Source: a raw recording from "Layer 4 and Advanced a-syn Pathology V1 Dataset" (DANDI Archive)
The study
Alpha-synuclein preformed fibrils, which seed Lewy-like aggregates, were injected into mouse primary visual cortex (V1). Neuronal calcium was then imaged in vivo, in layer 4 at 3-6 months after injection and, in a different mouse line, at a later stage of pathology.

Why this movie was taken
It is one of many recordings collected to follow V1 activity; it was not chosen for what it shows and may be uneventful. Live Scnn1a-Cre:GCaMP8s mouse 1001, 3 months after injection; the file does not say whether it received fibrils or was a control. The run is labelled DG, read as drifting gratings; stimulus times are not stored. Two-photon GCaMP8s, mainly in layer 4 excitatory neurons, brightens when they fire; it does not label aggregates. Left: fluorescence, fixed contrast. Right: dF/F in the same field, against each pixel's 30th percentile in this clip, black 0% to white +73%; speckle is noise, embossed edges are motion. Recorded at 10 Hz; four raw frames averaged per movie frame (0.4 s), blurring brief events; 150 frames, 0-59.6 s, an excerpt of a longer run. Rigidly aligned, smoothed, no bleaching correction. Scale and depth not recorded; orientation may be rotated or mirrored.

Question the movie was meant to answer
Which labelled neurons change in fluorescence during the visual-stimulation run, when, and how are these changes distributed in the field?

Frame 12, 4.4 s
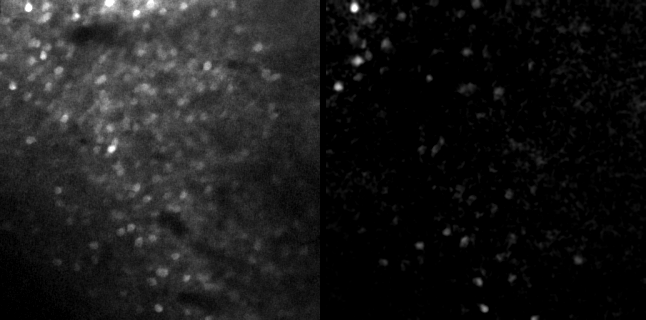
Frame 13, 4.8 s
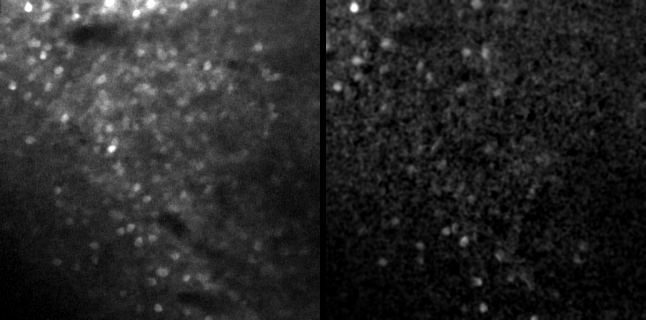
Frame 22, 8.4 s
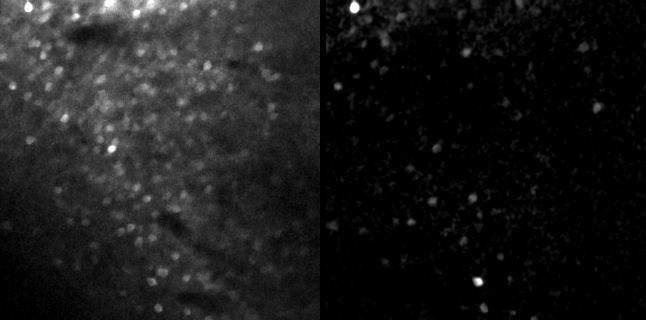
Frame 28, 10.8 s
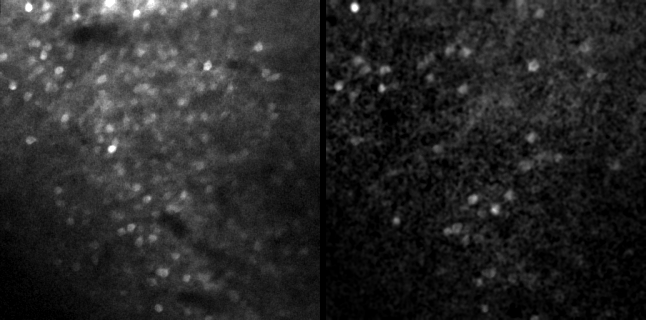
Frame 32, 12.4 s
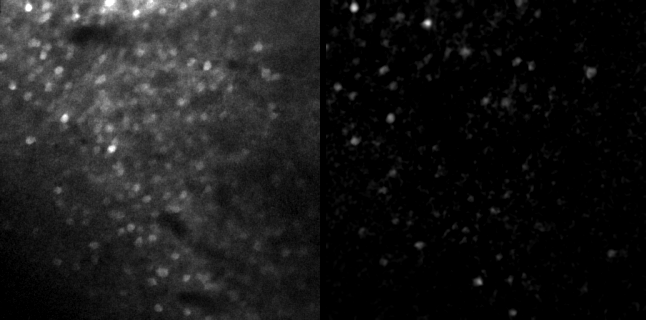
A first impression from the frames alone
The quiet, darker-than-surround neuron and the later dominant neuron are probably one cell with extreme states. In the close-ups the same position is dark relative to its surroundings at 3.2, 10.8 and 18.4-18.8 s, active at 11.6-12.4 s, intense at 39.2-50 s and weakly active again at 56.0 and 59.6 s. The notes describe these episodes but do not join the early dark spells to the later dominance. One cell would then alternate between near silence and many seconds of strong calcium signal. A 30th-percentile baseline raised by frequent firing would make ordinary silence look negative (inference), which explains the dark spells without a focus change. The switch from dark at 10.8 s to active at 11.6 s fits a firing onset better than slow drift.

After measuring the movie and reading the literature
Dark spot is a resting neuron, not darkening
A spot that looks darker than its surroundings early in the movie and later glows for about ten seconds is probably one ordinary nerve cell: it is never darker than its surroundings in the raw picture, and only looks so because the processed picture shows change relative to each pixel's own baseline while the surrounding tissue brightens.

Untested first: what drove the long bout, and whether a second cell lies above or below this one. Stimulus times, running, treatment and depth are not recorded, and only one plane and 600 of 1500 raw frames are in the clip.

What is seen: a layer 4 soma looks like a dark hole in the dF/F panel in all four named frames checked, then dominates the field from 39.2 s. In raw intensity it is darker than its ring in 0 of 150 frames, and at least 1.85 times brighter. The hole exists only in the ratio display.

Two things make it. The 30th-percentile floor clips the soma to black in 45 of 150 frames; a 5th percentile cuts this to 4. The late bout contributes, raising the soma's own 30th percentile from 394 to 410. But the soma is still below its ring in 52 frames at the 5th percentile, against 60 at the 30th. The rest of the effect is that neuropil brightens while the soma stays near its low end. That is most simply a cell at rest; active suppression is not excluded. Dark frames occur in 788 of 807 detected somata over six movies, so they are ordinary.

One cell is likely. Outlines in dark, early and late frames overlap the quiet outline by 0.83-0.89, difference images match (0.91), and static structure is stable while other somata do not jump at 39.2 s. Against this, the overlap is only 0.75 in the bout, sub-regions correlate 0.50-0.87, and the centroid moves 0.6-0.7 px, which clipping does not explain. A simulated second source 2 px or more away would have been detected; one 1 px away would look just like this. Still, 11 of 42 active somata shift as much, so the shift is not special.

The bout is the longest of 129 somata in this clip (9.6 s), with only the 12th highest peak. Runs of 8 s or more with dark frames occur in 7 of 132 somata in the same mouse at 5 months and 27 of 138 in mouse 1270, but in none of the other three opened movies. Two other somata rise over the same interval. Events near 8, 12, 16, 20 and 34 s fill the range between rest and plateau, so 'extreme states' is not supported.

Processing: the hole is produced by the display. Four-frame averaging hides single transients, so sustained firing and repeated events cannot be told apart; clipping makes peaks lower bounds; and the one-minute excerpt sets the baseline. The nearest paper opened already covers neuropil and baseline distortions. Nothing is left as new beyond one example.

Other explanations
1. Two nearly superimposed sources, or cells exchanging with focus: about 12%, focus exchange itself about 4%. For: 0.6-0.7 px shift, overlap 0.75, matched by a simulated source 1 px away. Against: 11 of 42 active somata shift at least as much (some somata gave no value), so it is not unusual; static structure is stable and there is no field-wide step.

2. Contamination from a separate dim neighbour at (66, 128): about 60% as a minor contributor. Trace correlates 0.0-0.30 with the less active soma, yet rises during the bout: bleed-through or co-activity.

3. True suppression while neuropil is active: about 8%. For: soma below ring persists at p5, and soma-minus-ring is at its floor in frames 9, 47 and 48 (-9 to +5 units). Against: a cell at rest gives the same picture, and raw F is within 5% of its low end. Only spikes or a full run could separate them.

4. Lateral motion or bleaching: about 2%. Residual shift at most about 0.5 px; no monotonic trend.

5. Fibril-related hyperactivity: untestable; treatment is unrecorded.

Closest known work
Nearest: PMC5823956 (FISSA; opened, passages). Same: neuropil mixes with the soma signal, can be larger than it, and subtraction then gives negative signals; baseline taken at the 5th percentile. Differs: a decontamination method; here no subtraction is done, and the darkness comes from per-pixel ratios with a p30 floor. Left as new: only this example, no new principle.

PMC8643497 (opened, passages). Same: PFF-seeded mouse cortex, two-photon GCaMP, 8th-percentile sliding baseline with neuropil correction. Differs: S1, GCaMP6s, striatal seeding, 9 months, population comparison of activity.

PMC6971207 (opened, passages). Same: V1 layer 4 calcium imaging including Scnn1a-Cre, gratings, F0 from a minimal bin in gray screen. Differs: GCaMP6f, plasticity question.

PMC7092962 (not opened, search opening only). Same: grating-driven mouse V1, larger responses towards layer 4. Differs: depth and tuning study.

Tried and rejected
My first claim that a lower baseline removes the dark spells: true for black pixels (45 to 4 frames), false for soma below ring (60 to 52); narrowed.

Clipping as cause of the centroid shift: the simulated shift went the wrong way.

Matching the cell in the two same-mouse movies: best normalised peak 0.17, no alignment; no positive control, so 'not matched', not 'absent'.

Stimulus periodicity: weak autocorrelation bump at about 12-15 s (up to 0.26), too weak to assign gratings.

Isolation of the bout: correlation with the population mean -0.06, but two somata correlate at 0.79 and 0.74 and rise over the same 39-49 s. So the bout is not unique to this cell.

Percentiles of the centroid-shift comparison came out undefined because some somata gave no value; only the count 11 of 42 is used.

